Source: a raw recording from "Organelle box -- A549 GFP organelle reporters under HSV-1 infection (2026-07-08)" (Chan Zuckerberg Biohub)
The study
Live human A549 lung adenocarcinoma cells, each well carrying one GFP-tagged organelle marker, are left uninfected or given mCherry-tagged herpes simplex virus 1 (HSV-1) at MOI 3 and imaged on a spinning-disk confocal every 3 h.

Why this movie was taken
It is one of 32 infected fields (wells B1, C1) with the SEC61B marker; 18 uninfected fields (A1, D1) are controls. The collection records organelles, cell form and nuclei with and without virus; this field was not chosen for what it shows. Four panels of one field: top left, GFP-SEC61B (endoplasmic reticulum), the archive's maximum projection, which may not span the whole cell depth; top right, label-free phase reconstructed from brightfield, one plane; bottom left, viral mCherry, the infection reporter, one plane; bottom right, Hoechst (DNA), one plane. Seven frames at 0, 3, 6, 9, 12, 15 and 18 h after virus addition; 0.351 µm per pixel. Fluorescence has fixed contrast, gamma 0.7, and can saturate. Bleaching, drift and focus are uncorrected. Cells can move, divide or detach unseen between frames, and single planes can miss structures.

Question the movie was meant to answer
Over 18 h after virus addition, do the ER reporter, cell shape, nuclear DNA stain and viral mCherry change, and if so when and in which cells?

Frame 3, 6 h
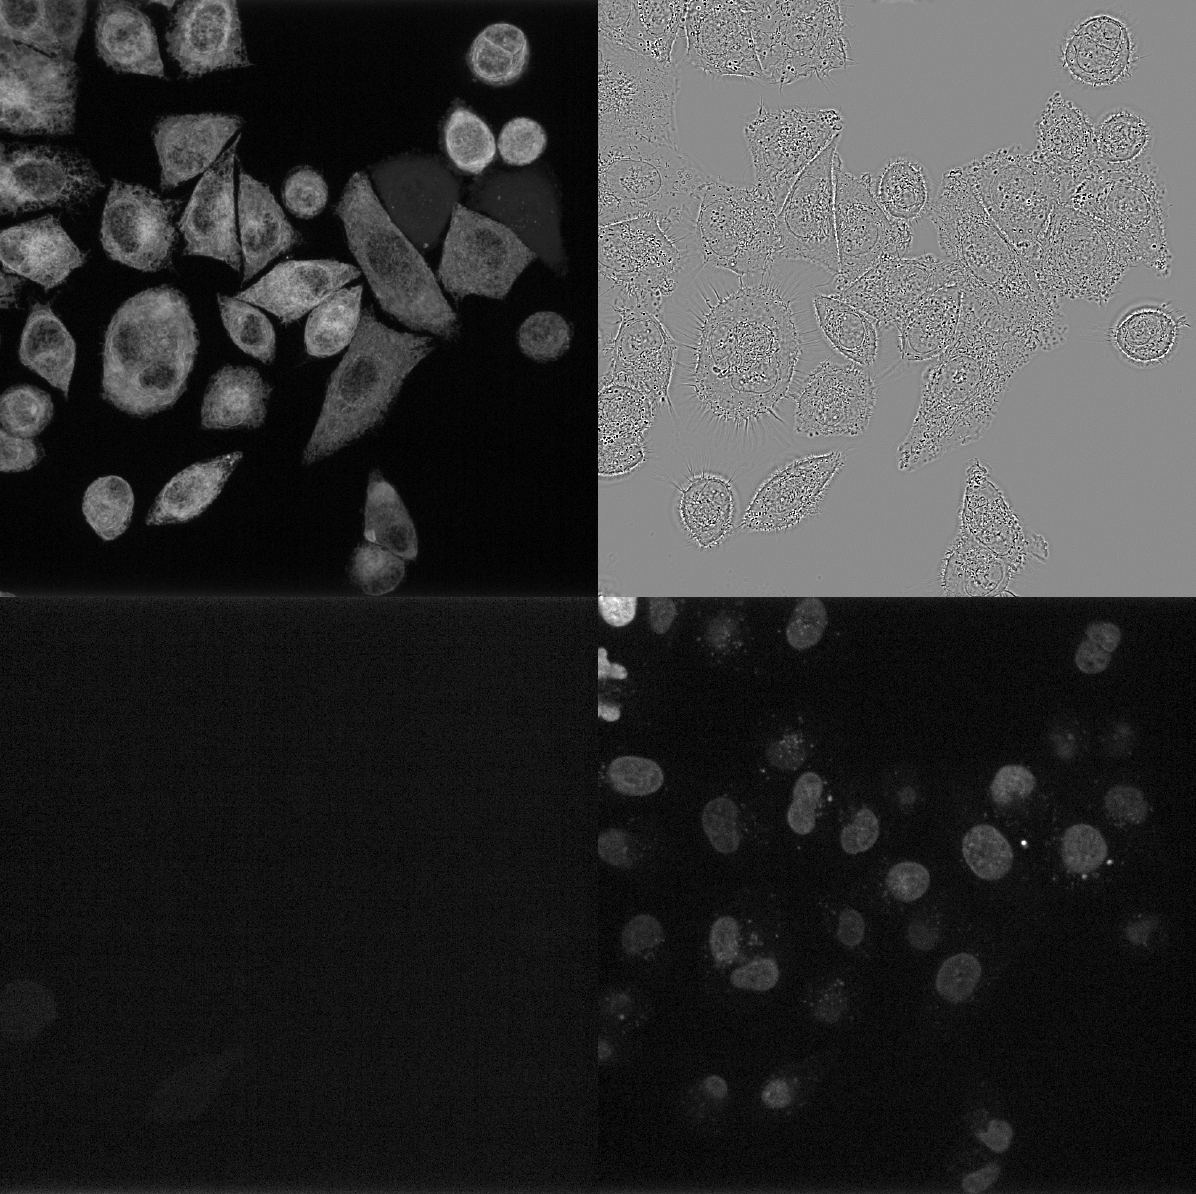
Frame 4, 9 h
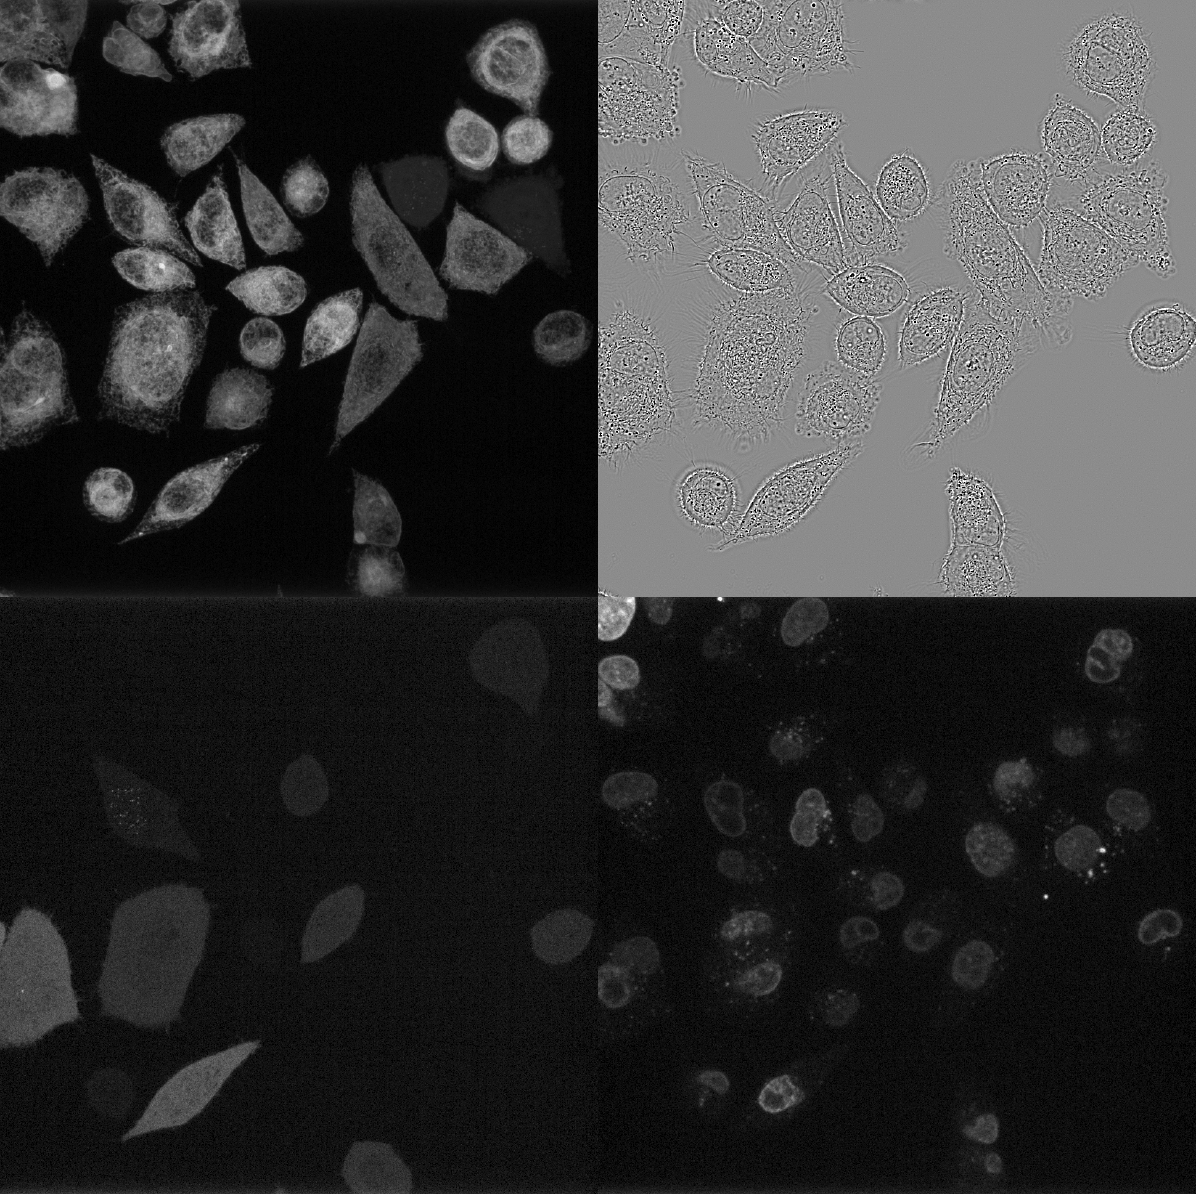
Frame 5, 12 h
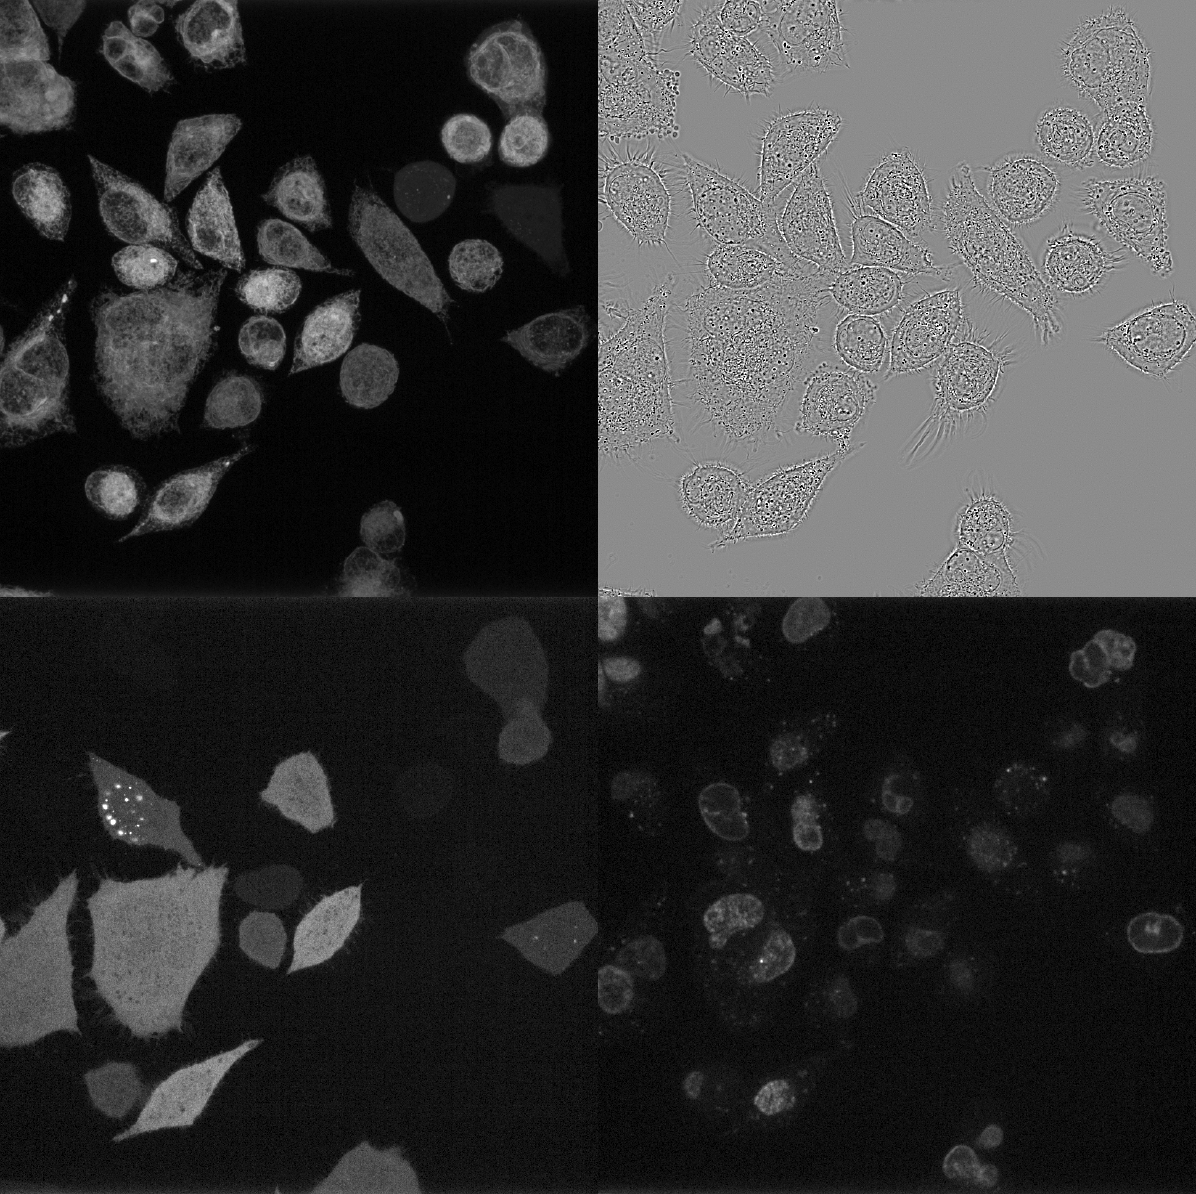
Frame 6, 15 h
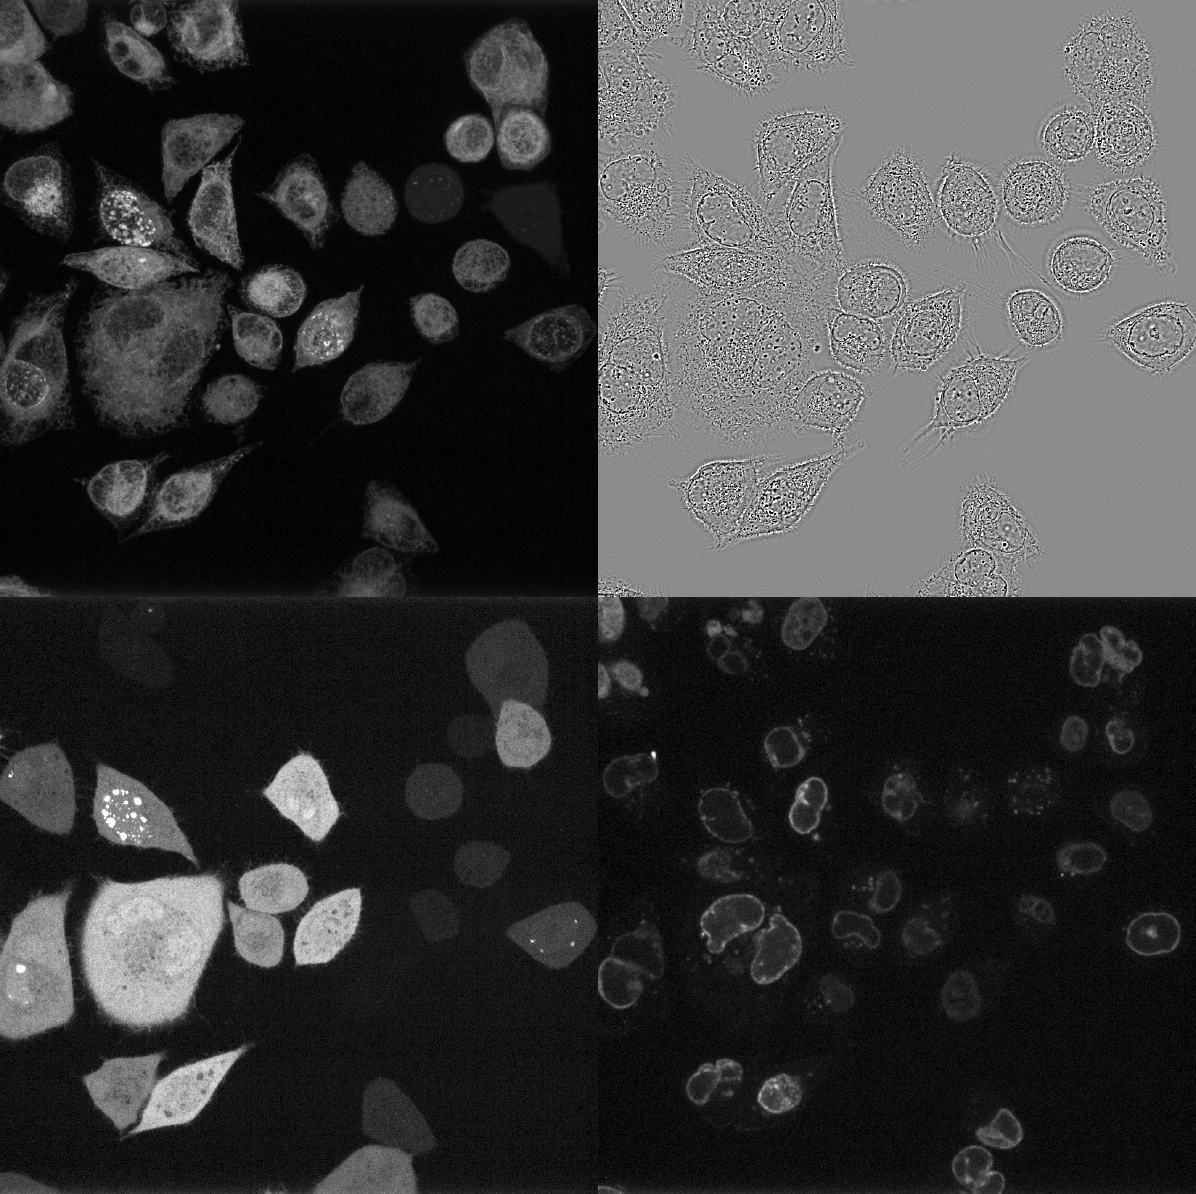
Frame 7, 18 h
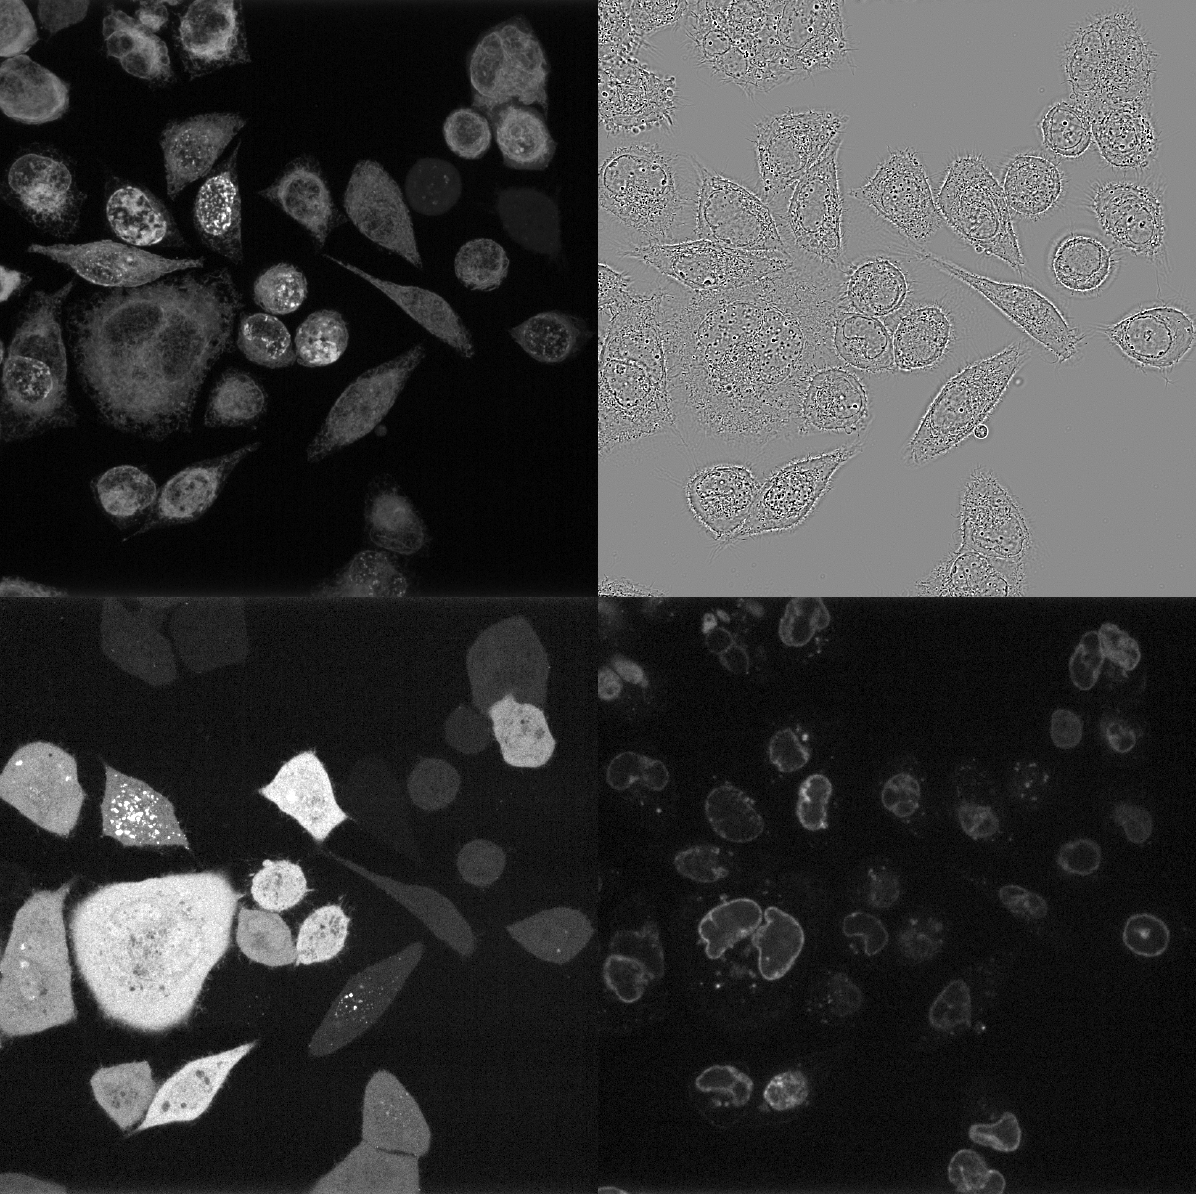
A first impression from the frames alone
Three adjacent mCherry-negative cells share late-infection nuclear and ER changes. Frames: all three have rimmed Hoechst and ER foci by 18 h without visible mCherry, and one has foci as dense as its bright neighbour. Uninfected fields rarely show rims, and show comparable ER gathering only in cells that look mitotic. Knowledge: reporter loss or promoter silencing can occur in recombinant virus stocks. Inference: besides a slow or defective reporter, their clustering raises local spread of a reporter-negative genome or a paracrine or contact response to infected neighbours. An MOI of 3 also leaves initial co-infection as an explanation.

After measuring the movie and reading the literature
Three infected-looking neighbouring cells lack the viral reporter
In one field of cells given a red-labelled herpes virus, three neighbouring cells show nuclear changes like those of red infected cells by 18 hours with almost no red signal, but whether they are infected was not tested.

What decides this finding is missing: no viral antigen, viral DNA, reporter sequence or later frame is available. Everything about infection and cause is inferred.

What is seen: by 18 h three neighbouring cells have Hoechst pushed into a rim (ratios 1.35-1.82, red neighbour 1.77) without visible red. Their mCherry is 6.5-7.6 beside a neighbour at 144. Two are not separable from stray light; the third has a trace excess of 1.2 units, partly shared with a glow outside it. The ER claim is narrower than stated. One cell has foci denser than any of 68 uninfected or 81 red nuclei. The other two are weak, with values a few uninfected nuclei also reach.

How rare is it? In four infected fields at 18 h, the trio are 3 of 13 dark cells and the only ones rimmed; none of the other 10 exceeds 1.2. The rim index is imperfect: 3 of 68 uninfected nuclei pass it, though these look different by eye.

The usual order is that red appears with or before the rim: 27 of 27 followed nuclei at the lowest cut. That weakens as the cut rises, with 5 of 27 after the rim at 20 units and 11 of 27 at 40. Dim red with an advanced nucleus is therefore part of a spectrum, and one cell in another well is rimmed with dense foci and very dim red. The trio is the extreme of this, which favours infection with a slow, low or missing reporter (about 65%).

A contact response is not excluded (about 20%). Dark cells elsewhere stay unrimmed, but only one of ten stayed near a bright cell from 12 h, and none as near as cells A and C of the trio. Local spread is possible in time, since secondary peaks at 8 and 11 h are published, but no dark source cell is seen. The clustering is post hoc (2-4% of triplets).

Could processing produce it? GFP is a maximum projection, so foci may lie above or below the nucleus rather than in it. Red and Hoechst are single planes and could miss structures, but Hoechst cuts these nuclei and nearby cells are vivid. Display conversion and 8-bit scaling limit detection of very faint red.

Reporter-negative infected cells are known (PMC12153267), as is variable onset (PMC5671993). What remains new is one small patch. Practical caution: dark cells in these fields should have their nuclei checked before use as uninfected.

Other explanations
1. Contact or paracrine response without infection, about 20%. My first version gave 8% and overstated the control. Seen: 0 of 10 other dark cells has a rim above 1.2. But most came near a bright cell late. Distances from nucleus to nearest bright pixel at 18/15/12 h are: A 36-43/37-46/47-55, B 55/59/87, C 22/19/20 px. Only 1 of the 10 controls was similarly close throughout (B_1_14 y424 x104, 57/60/66 px; rim 1.10); C_1_15 y118 x392 was at 34/49/129 and C_1_3 y167 x401 at 48/105/240. No control matches A or C. This rival is weakened, not excluded.

2. Local spread of a reporter-negative genome, about 8%, overlapping the infected explanation. For: clustering, and secondary infection peaks at 8 and 11 h published in another cell type (PMC6570482). Against: no earlier dark rimmed source cell is seen and the rims appear close together in time.

3. Independent initial infection with chance adjacency: compatible, post hoc fraction 0.02-0.04.

4. Imaging artefact for absence of red, about 5%: red is one plane, but Hoechst cuts these nuclei and adjacent cells are vivid in the same frames. GFP bleed-through is not seen.

5. Stress, early apoptosis, or unusual nuclear shape, about 10%, most plausible for C: a few uninfected nuclei pass the rim cut. Nuclei are not fragmented.

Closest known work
Nearest: PMC12153267 (passages opened). HSV-1 with TagRFP-ICP47 and Venus-Us11; 25% of HeLa cells were TagRFP-positive and Venus-negative at 24 h. Same: infected cells can lack a viral reporter. Different: a late-protein fusion with a second reporter proving infection; no nuclear rim or ER measured in the passages read.

PMC5161387 (passages opened): mCherry HSV-1 (CMV promoter); fluorescence tracks viral gene expression and number of replicating genomes. Advanced dark cells would be unexpected if this virus behaves alike, which is unknown.

PMC5671993 (passages opened): mCherry HSV-1, MOI 5, Vero; onset varies by more than 3 h. Same variability; no ER or rim.

PMC6570482 (passages opened): ICP4-negative cells were abortive; secondary peaks at 8 and 11 h.

PMC7948757 (passages opened): dual reporter; cells without viral signal are counted as noninfected.

PMC6832731 (passages opened): chromatin marginalisation with replication compartment growth.

PMC4234296 and PMC5138200 (abstracts only): silenced GFP in latent KSHV; HSV-1 genomes initiating expression.

Left as new: only a single-field case of rim change with near-absent reporter in three neighbouring A549 cells.

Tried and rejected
GFP bleed-through as A's trace red: not supported. Glow from bright neighbours: can explain B and C and part of A. My first claim that dark cells next to bright ones stay normal from 9 to 18 h is withdrawn: contact was not long in most. My claim that red always comes at or before the rim holds only at the lowest cut. The dark 'rimmed' nucleus at 9 h in C_1_3 is a bright lobed nucleus without hollow rim. Searches found no direct match for non-red HSV-1 stock variants or SEC61B foci. Segmentation misses faint or out-of-plane nuclei and splits A in two.

